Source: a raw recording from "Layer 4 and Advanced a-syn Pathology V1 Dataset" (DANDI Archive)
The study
Alpha-synuclein preformed fibrils, which seed Lewy-like aggregates, were injected into mouse primary visual cortex (V1), and neuronal calcium was imaged there in vivo months later. The file does not say whether this mouse got fibrils or was a control.

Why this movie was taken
It is one of many runs collected to follow layer 4 activity 3-6 months after injection; this is a spontaneous activity run at 6 months, not chosen for what it shows. Live Scnn1a-Cre:GCaMP8s mouse, two-photon imaging. GCaMP8s, mainly in layer 4 excitatory neurons, brightens when they fire; it does not label aggregates. Left: fluorescence, fixed contrast. Right: same field, rise above each pixel's 30th percentile in this clip (dF/F), black 0% to white +129%; fine speckle is noise, embossed edges are tissue motion. Imaged at 10 Hz; 4 raw frames averaged per frame, so 0.4 s per frame, 150 frames, 0-59.6 s, an excerpt (raw frames 1213-1812 of 3000). Frames rigidly aligned and smoothed; no bleaching correction. Brief events are blurred by averaging, and steady activity may be hidden in the right panel. Scale not recorded; picture may be rotated or mirrored.

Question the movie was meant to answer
What spontaneous calcium activity, if any, do the labelled neurons in this field show over about a minute, and how is it distributed across cells and time?

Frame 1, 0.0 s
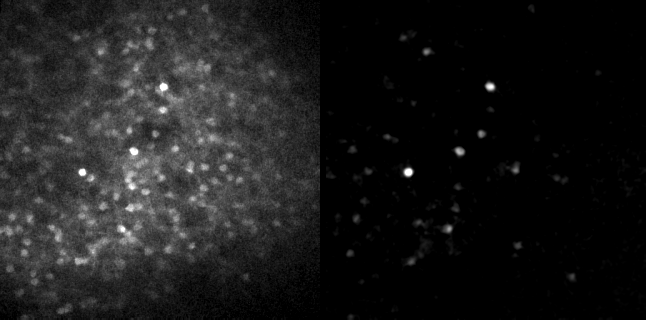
These are mostly layer 4 excitatory neurons of mouse V1, the main cortical recipients of visual input from the thalamus. They also excite one another, project strongly to layer 2/3, and are restrained by local inhibitory cells that are probably unlabelled here. When a neuron spikes, voltage-gated channels admit calcium, which binds GCaMP8s and brightens the soma; the signal outlasts the spikes as calcium is cleared. This run probes spontaneous firing, driven by ongoing thalamic and recurrent input and by the animal's arousal. Alpha-synuclein aggregates could disturb synapses and excitability, but they are not labelled and this mouse's treatment is unknown, so pathology cannot be read from the frame.

The network is already active, but sparsely. Well over a hundred somata are discernible in fluorescence, yet only a few stand far above their own low-activity level: two very strongly, a third clearly, and a couple of dozen others weakly. These cells are scattered among quiet neighbours, which argues against a field-wide synchronous event at this moment. Resting brightness is a poor guide to firing: the bright soma just beside one of the strongest responders shows almost no rise, probably because of high indicator expression or steady calcium. Faint haze between the lower somata may be neuropil activity. Since the clip opens mid-recording, when these transients began is unknown.

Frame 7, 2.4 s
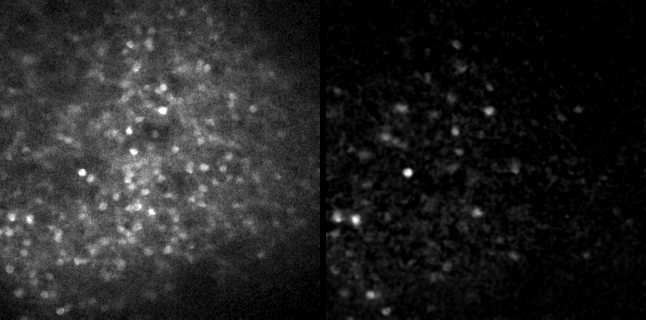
Activity passes from one sparse set of neurons to another, without recruiting the field as a block. The upper of the two strongest cells loses about half its rise by 1.6 s and three quarters by 2.4 s, so its firing probably tapers while calcium is cleared from the soma. The other stays high throughout, easing only slightly in the first second and then holding level, so it probably keeps firing.

New cells start at staggered times. A neuron near the lower edge is up from 0.4 to 2.0 s, then fades as a neighbour rises. Another soma peaks around 1.6 s, and two nearby cells climb together to 2.4 s, perhaps through shared input. The bright soma below the fading strong cell now rises too, so its resting brightness did not mean it was unresponsive.

A faint, patchy rise between somata begins at 0.4 s in the lower and left field, while the upper right stays dim. That regional pattern fits local neuropil activity in axons and dendrites better than a change in overall brightness, though out-of-focus cells could add to it.

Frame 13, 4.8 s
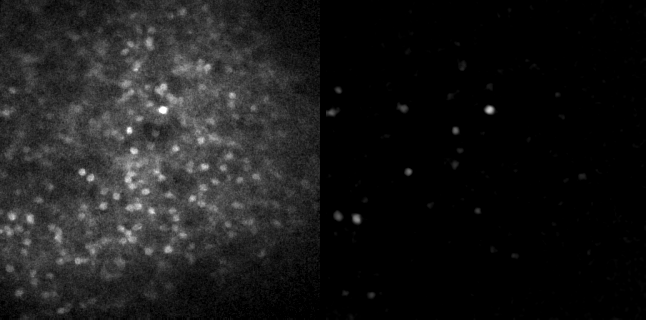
The population quiets over these 2.4 s, and the activity left is held by a small set of neurons. The soma that had stayed strongly active loses a third of its rise between 2.4 and 3.2 s, then declines more slowly. The neighbouring pair that climbed together also fades together, which keeps shared input plausible. These tails last seconds, far longer than the indicator itself needs (jGCaMP8s half-decay is about 0.2 s in fly visual neurons [PMC10060165]), so firing is probably tapering rather than stopping.

The bright soma that began rising late does the opposite: it holds and slightly strengthens to 4.8 s, so the decline is not uniform. A cell at the left edge rises around 3.2-3.6 s and then fades.

The signal between somata shifts toward the upper left, peaks there at 3.2 s, then collapses across the whole field by 4.8 s, to about 12% below its usual level. Fine tissue texture becomes no sharper as it goes, so a refocusing is not needed to explain the loss. Axons and dendrites are probably less active as recurrent or thalamic drive eases.

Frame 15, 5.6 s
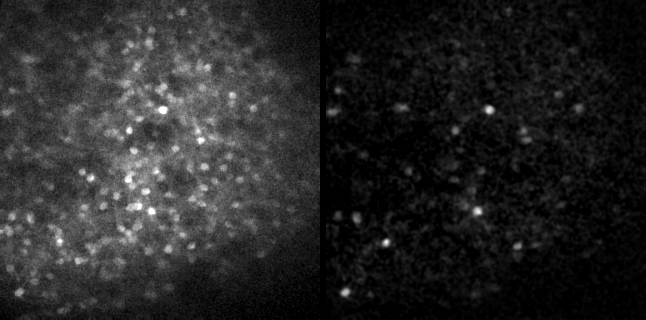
A new wave of firing begins, ending the quiet spell: several scattered layer 4 neurons switch on within about 0.8 s. A lower-central soma, barely raised at 4.8 s, climbs through 5.2 s to become the strongest by 5.6 s. Two cells toward the lower left rise alongside it, one from almost nothing, and weaker cells join on the right. Such fast, near-simultaneous onsets suggest brief bursts, perhaps triggered by shared thalamic or recurrent drive. Most somata still stay quiet, so this is sparse recruitment.

The late-rising bright soma remains high, so it probably keeps firing across the lull and the new wave. Meanwhile, a cell left of centre and a lower-left pair fade slightly further, so the active set is turning over.

A faint rise between somata returns across most of the field in the same two steps as these cells start. The tissue stays still and fine structure stays sharp, so this is better read as neuropil activity returning with the wave than as a focus shift.

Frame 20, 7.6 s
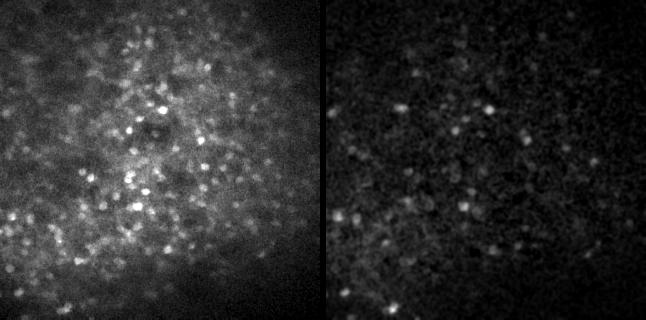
The wave started near 5.6 s is winding down cell by cell, and other layer 4 neurons are taking over. The lower-central soma loses half its rise by 7.2 s, while its immediate neighbour climbs from about 6.4 s, peaks near 7.2 s and stays raised. That could be local excitation from one to the other, but staggered responses to common input would look the same. The two lower-left cells that started with the wave hold until about 7.2 s and only then fall, so their near-simultaneous start was probably followed by sustained firing rather than a single brief burst.

By 7.6 s, a neuron at the left edge and another at the bottom have switched on within about 0.4 s, fast enough for fresh bursts. The long-active bright soma slowly weakens but remains high.

The signal between somata thins across the lower left at 6.0 s while the strong cells there stay active, then builds by 7.6 s to its highest level so far, about 9% above usual and strongest at lower left. It therefore does not simply follow those cells, and since the tissue stays still and sharp, other inputs or out-of-focus neurons are the likelier source.

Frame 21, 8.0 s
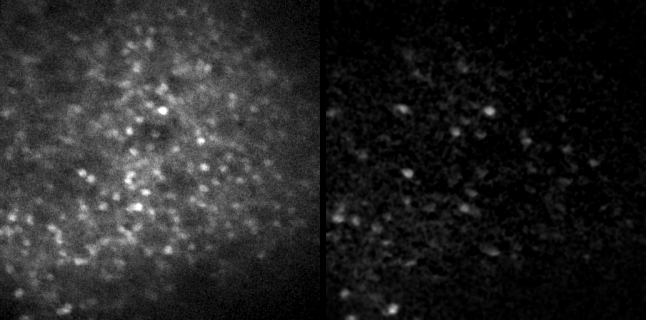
One layer 4 neuron left of centre switches on, climbing from a faint rise at 7.2 s through 7.6 s to a clear one by 8.0 s, though still below the strongest cells. A rise this steep fits a fresh burst of spikes, since GCaMP8s follows calcium entry quickly. The soma touching it had risen weakly and loses most of that rise over the last step, so the two are not driven together here, although a small tissue shift could favour one cell over the other.

Most other active cells weaken: the lower-central neuron, the two at the lower-left edge and one higher on the left edge. The long-active bright soma and a cell level with it to the left hold most of their rise, probably through continued firing. The bottom neuron that had just started stays the brightest responder.

The signal between somata drops across nearly the whole field at once. Shared input may have eased, but many somata also look stretched and blurred, so tissue movement probably explains part of this loss and of the weaker cells' apparent fading.

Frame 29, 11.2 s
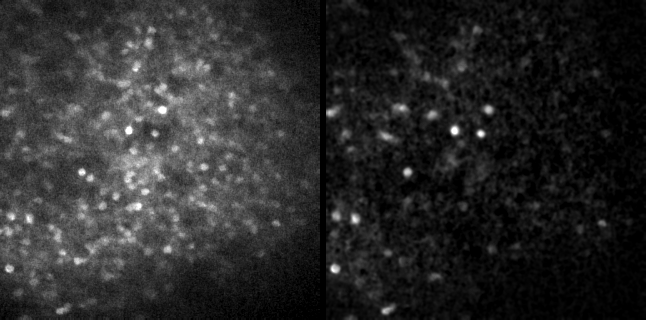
Firing shifts again among scattered layer 4 neurons, mostly in the left half of the field. The left-of-centre cell that switched on at 8.0 s climbs steeply by 8.4 s, stays near its peak to 10.4 s, then falls. Its fast onset was therefore followed by about two seconds of continued firing rather than one brief burst, while the soma touching it stays near baseline.

As it peaks, two cells at the dark gap near the centre take over: a small soma lying inside the gap strengthens at 9.6 s, one on the gap's left border follows at 10.0 s, and both keep climbing to 11.2 s. Their close timing suggests common input, as do several weaker cells to their left that rise over the same steps, although movement could add to those. A lower-left edge neuron starts later, clear at 10.4 s and strong by 11.2 s, so recruitment stays staggered.

The left-edge pair regains strength by 9.6-10.0 s, supporting tissue movement as part of its earlier dip. From 10.0 s, a local haze below the gap may be neuropil or out-of-focus neurons.

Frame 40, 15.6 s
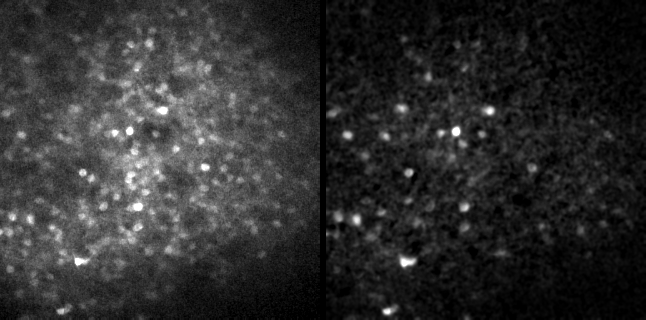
Firing becomes more persistent in a few layer 4 neurons while others turn over. The two cells at the dark gap now part ways: the one on its border stays near its peak, while the soma inside it weakens to about half by 15.6 s. Any input they shared at onset therefore did not keep both firing equally; the border cell, high since about 10 s, probably spikes repeatedly. A bottom-edge neuron climbs over the same period to join the strongest cells, and the left-edge pair stays strongly active.

Two apparently touching somata in the lower left differ in onset. One ramps from about 11.6 s, which suggests accumulating spikes, while the other jumps from faint to near its peak between 13.6 and 14.4 s, more like a burst that then continues. Overlapping light could make their signals mix.

A soma beside the border cell and another near the left edge become clear together by 14.0 s. The lower-left edge neuron has faded by 13.2 s, so its activity was brief. A cell left of centre falls to a faint rise by 13.6-14.4 s, then revives by 15.6 s. Diffuse signal also builds from 14.0 s, strongest at lower left, either neuropil activity or movement.

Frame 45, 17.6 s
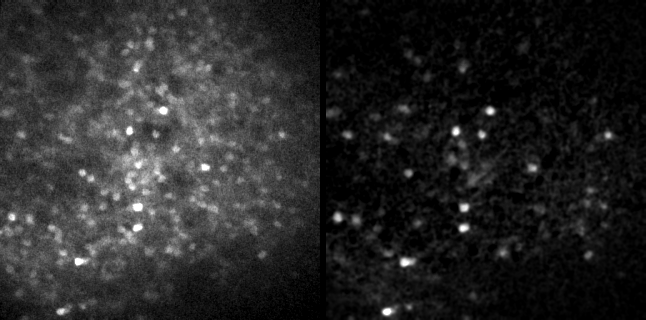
A left-of-centre layer 4 neuron, already partly raised at 15.6 s, jumps to one of the strongest signals by 16.0 s. It stays high for about a second, probably through repeated spiking, then drops to about half its peak by 17.6 s. As it begins to weaken, two neighbouring lower-central neurons take over. The lower one rises at 16.8 s, peaks at 17.2 s and eases by 17.6 s, while the upper strengthens and holds. Their close timing fits shared input or mutual excitation, though their peaks are not identical.

Activity also extends toward the right: one central-right neuron strengthens by 17.2 s, and another near the right edge climbs to a clear rise by 17.6 s. At the lower-left edge, one neuron brightens in that last step while its neighbour fades, so nearby cells need not fire together. The persistent cell by the dark gap stays high, but its neighbour almost disappears.

The signal between somata reaches its highest level so far at 16.4 s, about 14% above usual across the whole field, while many cells are active at once. It then declines over the next second as several left-side cells fade. Widespread shared drive that rises and eases would explain both, with some contribution from movement.

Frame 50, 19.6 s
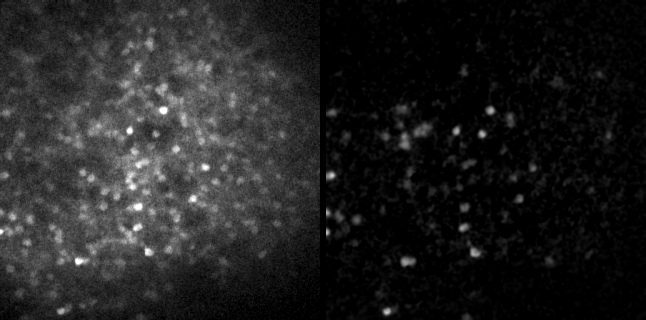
The earlier cohort of layer 4 neurons winds down, and a different set starts firing by 19.6 s. The lower-central pair declines together after 18.4 s. Just before that, the lower cell had recovered from its slight dip, so it probably fired again rather than simply decaying. The bright cell beside the dark gap also fades gradually, as does the right-edge neuron, while the small soma in the gap strengthens by 18.0 s and holds to about 19.2 s.

A neuron between the central and lower-left groups appears at 18.4 s, peaks at 18.8 s and is almost gone by 19.6 s, which fits a short burst.

In the last step, a neuron below the fading pair and another to its right switch on, and a left-edge cell strengthens. Diffuse signal at upper left at 19.2 s resolves into several soma-sized spots, perhaps a locally co-driven cluster. Signal drops across the field in that step, so a focus shift may exaggerate the fading and sharpen this cluster.

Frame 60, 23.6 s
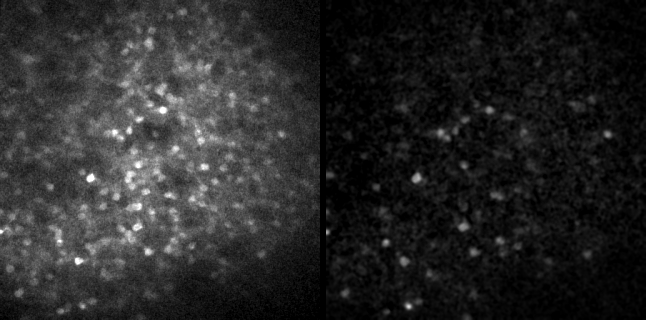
The network sinks into its deepest lull so far, then a mostly different set of layer 4 neurons restarts. A neuron bordering the dark gap peaks at 20.4 s, then fades over about two seconds. That is slow enough that some spiking probably continued during the decline. The upper-left cluster and the bottom-edge neuron also fade, and by 21.6 s only a few cells are clearly raised. Another neuron beside the gap stays high throughout, so its firing does not follow the population.

The diffuse signal falls to its minimum at 22.0 s, about 14% below usual. Fine tissue structure hardly shifts, so a real drop in neuropil activity, perhaps from weaker shared drive, is the likelier reading.

Recovery is staggered and brings in new members. The neuron that ramps up left of centre from about 22.4 s, among the strongest by 23.6 s, is not the cell that fired there at 8-10 and 16 s but the soma touching it, which had stayed near baseline. A lower-central cell revives by 22.8 s, and by 23.6 s a right-edge neuron, a bottom-edge neuron and a small group left of the gap have joined. The diffuse signal returns alongside them, consistent with renewed shared input but not proof of it.

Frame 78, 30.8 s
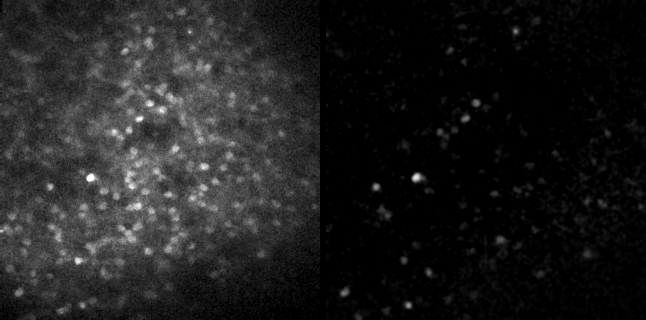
The restarted activity settles into sustained firing in a few layer 4 neurons. The left-of-centre neuron that was ramping up becomes the strongest by 24.0 s and stays there to 30.0 s, far longer than GCaMP8s decay after one burst, so it probably spikes repeatedly. A soma left of the gap also stays raised for most of this time, as does the bottom-edge neuron.

Others join gradually: a neuron to the left builds all the way to 29.2 s, one of the touching lower-left somata revives, and by 28.4 s two cells bordering the gap and another at lower right are strong, one of the largest active sets so far. The lower-central cell that had revived fades by 26.0 s. Slowly shifting shared drive or recurrent excitation could sustain this overlap.

The set then unwinds in order. The lower-left soma falls from 28.8 s, the left and gap cells from about 29.6-30.0 s, and only at 30.8 s does the signal between somata collapse. The left-of-centre neuron stays strong through it, and a small spot appears near the top. Because the cells decline first and keep falling against their own surroundings, reduced firing is more likely than a focus shift, though a small movement could exaggerate the last step.

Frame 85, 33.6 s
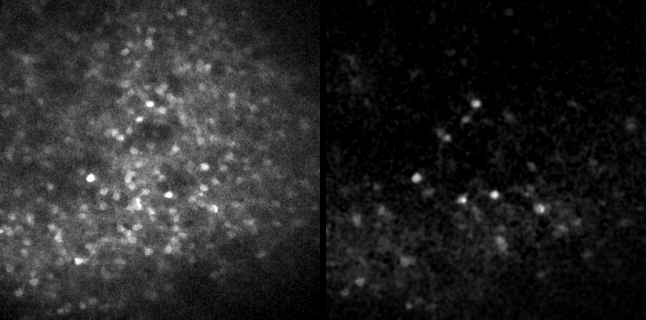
The network passes through another deep lull, then restarts with a few layer 4 neurons at the gap and below the centre. The field stays quiet from 30.8 to 32.0 s, and signal between somata nearly vanishes at 31.6 s while fine structure is largely kept. That persistence makes a real drop in shared drive more plausible than the 30.8 s frame alone suggested, though a lasting small focus change is not excluded. The strong left-of-centre neuron stays high throughout, strengthens near 32.8 s and eases by 33.6 s, so it probably keeps spiking without the wider population. A weaker cell to its left fades.

Recovery is staggered and begins inside the lull. A neuron above the gap brightens at 31.2 s, when diffuse signal is still falling, and is strong by 32.8 s. A central neuron gains a modest rise during the lull, then becomes one of the strongest by 32.8 s and holds. Its left neighbour and a cell to its lower right become strong only at 33.6 s, perhaps through local excitation or later shared input. Diffuse signal returns by 32.8 s and then concentrates in the lower half, suggesting regional neuropil activity, although movement could contribute.

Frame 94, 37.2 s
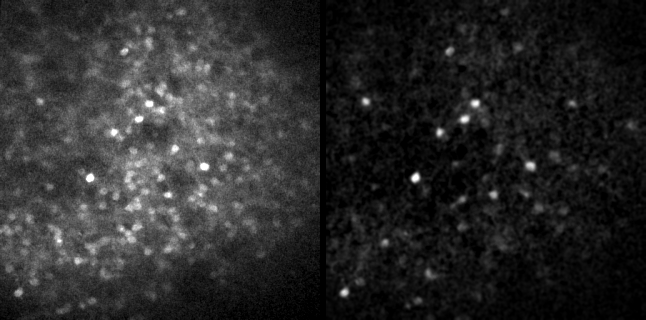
Firing moves from the cells below the centre to neurons around the dark gap and farther out. The central neuron stays near its peak to 35.2 s, then weakens. Of the two cells that became strong at 33.6 s, the lower-right one peaks at 34.0 s and drops first, while the left neighbour holds to 34.8 s before fading. The trio thus winds down together but not in lockstep, compatible with fading shared drive or recurrent support. The neuron above the gap, already strong at 33.6 s, stays among the strongest throughout, probably by repeated spiking. An upper-left neuron and a right-central one climb from 34.4 s to strong signals at 36.0 s, a ramp that suggests accumulating spikes.

A faster wave follows at 36.4-37.2 s. Two more cells beside the gap and one at the lower-left corner strengthen, while the left-of-centre neuron, sagging until 36.0 s, rebounds sharply, so it probably tapered and then fired again. In the adjoining pair left of the gap, the dominant soma switches, so neighbours can alternate.

The lower-half haze thins by about 35.2 s, then a more even signal returns across the field with this wave. Renewed widespread input is plausible, though movement could contribute.

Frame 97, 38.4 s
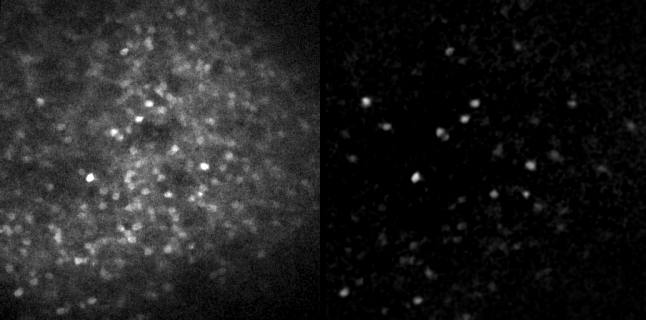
The layer 4 wave holds in its core cells while the signal around them collapses. The left-of-centre neuron, the upper-left neuron, those bordering the gap and the right-central cell all stay raised to 38.4 s, easing only modestly, so they probably keep spiking. A few cells join late: a neuron between the left edge and the gap and one at the bottom appear by 37.6 s and persist, and a small lower-right soma becomes clearer. The lower-left corner neuron fades gradually, while a weaker cell nearby is lost sooner. In the adjoining pair left of the gap, the weaker soma rises again beside its still-active partner, so they can overlap as well as alternate.

Diffuse signal persists to 38.0 s, then nearly vanishes in one step, most completely at left and centre. Shared neuropil input may have dropped, but such an abrupt loss could also reflect a focus shift. Less background light could account for part of the simultaneous somatic dimming.

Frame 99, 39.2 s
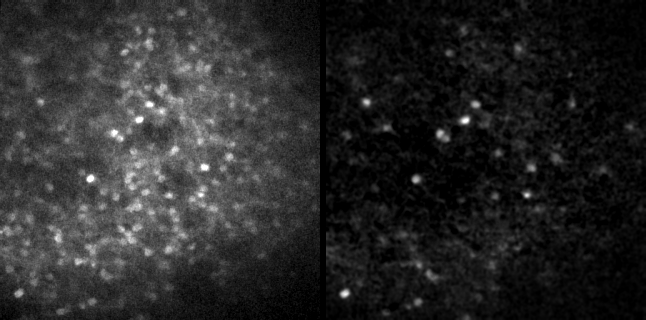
The wave's core layer 4 neurons now diverge: some fire harder while others taper. Beside the dark gap, one neuron strengthens steadily to become the brightest responder, while the cell just above it holds or slightly weakens. The small lower-right soma climbs, and the right-central neuron near it recovers part of what it had lost. The lower-left corner neuron, which had been fading, jumps to a strong signal by 39.2 s, suggesting a fresh burst. In the adjoining pair left of the gap, both somata rise again; the weaker one gains proportionally more but stays behind its partner, so both are probably spiking now.

The left-of-centre neuron loses signal, and the cell between the left edge and the gap eases, even as the diffuse light returns from 38.8 s. Lost background therefore cannot explain their continued dimming; reduced firing is more likely, though a small tissue shift could contribute. The returning haze is strongest in the lower field, compatible with renewed neuropil input there, but its rapid reversal leaves movement possible.

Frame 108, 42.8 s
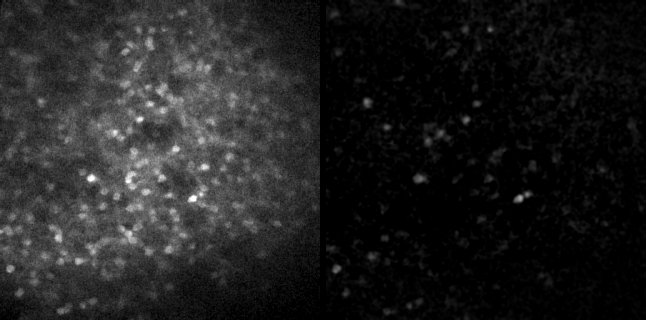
The network slides from sustained firing in its core layer 4 cells into another lull, though one neuron starts firing within it. The left-of-centre neuron rebounds from 40.0 s and peaks near 40.8-41.2 s, so its earlier dimming was only a brief taper. A fainter shoulder appears beside it and lasts, either an adjacent cell or a small tissue shift. The cell above the main gap neuron also recovers, while the lower-left corner neuron's new burst fades quickly.

A field-wide surge then passes. Diffuse signal climbs to about 11% above usual at 41.2-41.6 s, strongest at lower left, where an edge neuron fires strongly at 41.6 s. Within a second both weaken: the haze collapses by 42.4 s, and the core cells dim together to 42.8 s. Falling shared drive is plausible, but a focus shift could exaggerate this synchrony.

Against that decline, a soma touching the small lower-right cell goes from inconspicuous to the field's strongest response within 0.4 s. Its marked fluorescence rise fits a fresh burst that does not require population-wide activation.

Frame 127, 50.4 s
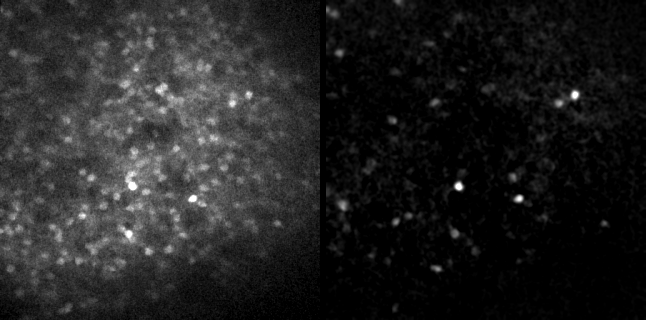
The network swaps its old core for three layer 4 neurons that fire persistently, far apart, while most of the population stays quiet. By 44.0 s the left-of-centre neuron and the cells around the gap have nearly lost their signal, as diffuse signal passes through a low at 43.6 s. The lower-right soma that burst at 42.8 s dips at 44.0 s, then climbs to a very strong rise by 45.2 s and stays high to 50.4 s, so that burst opened several seconds of probable repeated spiking. Its small touching partner fades, so they are not locked together.

A brief wave at 44.0-44.4 s starts the other two. The right-hand neuron jumps to a very strong rise, sags, then climbs again to a plateau from 46.8 s; the lower-central one starts in the same step and builds to a very strong rise by 46.4 s. Several other cells flash for about a second with them, and the diffuse signal rises. A shared input could have triggered this wave, but only these cells keep firing, so their persistence needs selective drive or intrinsic support.

A neighbour of the right-hand cell joins from 48.0 s, perhaps through local excitation, while a cell above the gap rises only briefly. Upper-right haze peaks near 49.2-49.6 s and thins while those neurons stay high, so weaker neuropil input did not silence them.

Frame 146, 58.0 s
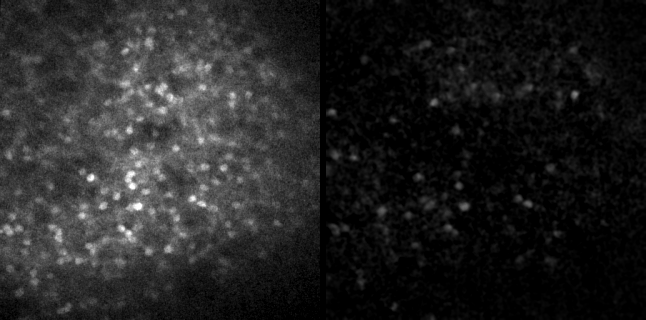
The three-neuron firing pattern ends, and no equally strong set replaces it. The right-hand neuron goes first, weakening from 52.4 s, while the lower-central and lower-right cells stay strong to 54.4 s. Those two then halve by 55.6 s and lose most of their signal by 56.4 s, so sustained spiking stopped or sharply tapered. The diffuse signal had dipped at 52.4-52.8 s and returned without silencing them, so their firing did not track the surrounding neuropil.

A different neighbour of the lower-right cell, on the side away from its earlier partner, rises by 51.6 s and outlasts it, becoming the brighter of the two by 56.0 s. The handover is concentrated near 55 s. As the old set drops, a neuron at the gap's border, one left of the lower-central cell and several at the left and lower right appear at 54.8-55.2 s, then weaken; another cell below the lower-central one is clear by 56.8 s. Many scattered weak cells fade in the same steps, and the fine tissue texture also changes then, so a small focus shift may exaggerate this exchange.

Haze appears at lower left, then in the upper field by 58.0 s, perhaps regional input that recruits few somata strongly.

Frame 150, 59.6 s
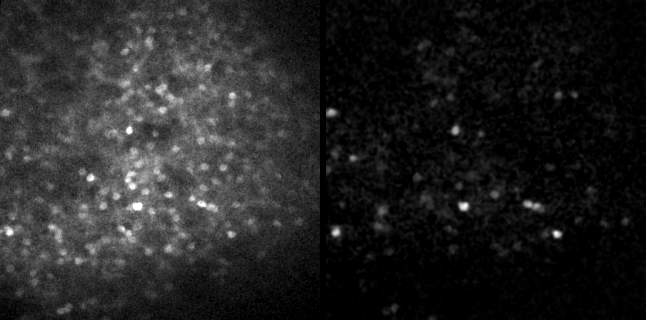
The lull ends with a fast, sparse wave. Within 0.4 s, by 58.4 s, widely separated layer 4 neurons rise together: the cell below the former lower-central one, the soma that had outlasted the lower-right cell, one at the dark gap's border, one farther lower right and several near the left edge. Such synchrony across distance suggests brief shared thalamic or recurrent drive. Most neighbours barely change, so a focus shift alone is unlikely to explain it.

The responders then diverge. The lower-central, gap and lower-left edge cells hold or strengthen to 59.6 s, probably by continued spiking. The soma that outlasted the lower-right cell eases as an adjoining one builds to 59.2 s, and another left-edge cell fades. The neuron farther lower right climbs again at 59.2 s, so it probably adds more spikes.

The upper haze largely vanishes as the wave starts, while diffuse signal rises in the lower field where most of the strong responders lie, so neuropil and somata shift together here. Across this minute, activity is sparse and shifting, mixing short bursts with firing lasting seconds; without known treatment, it cannot be tied to alpha-synuclein.

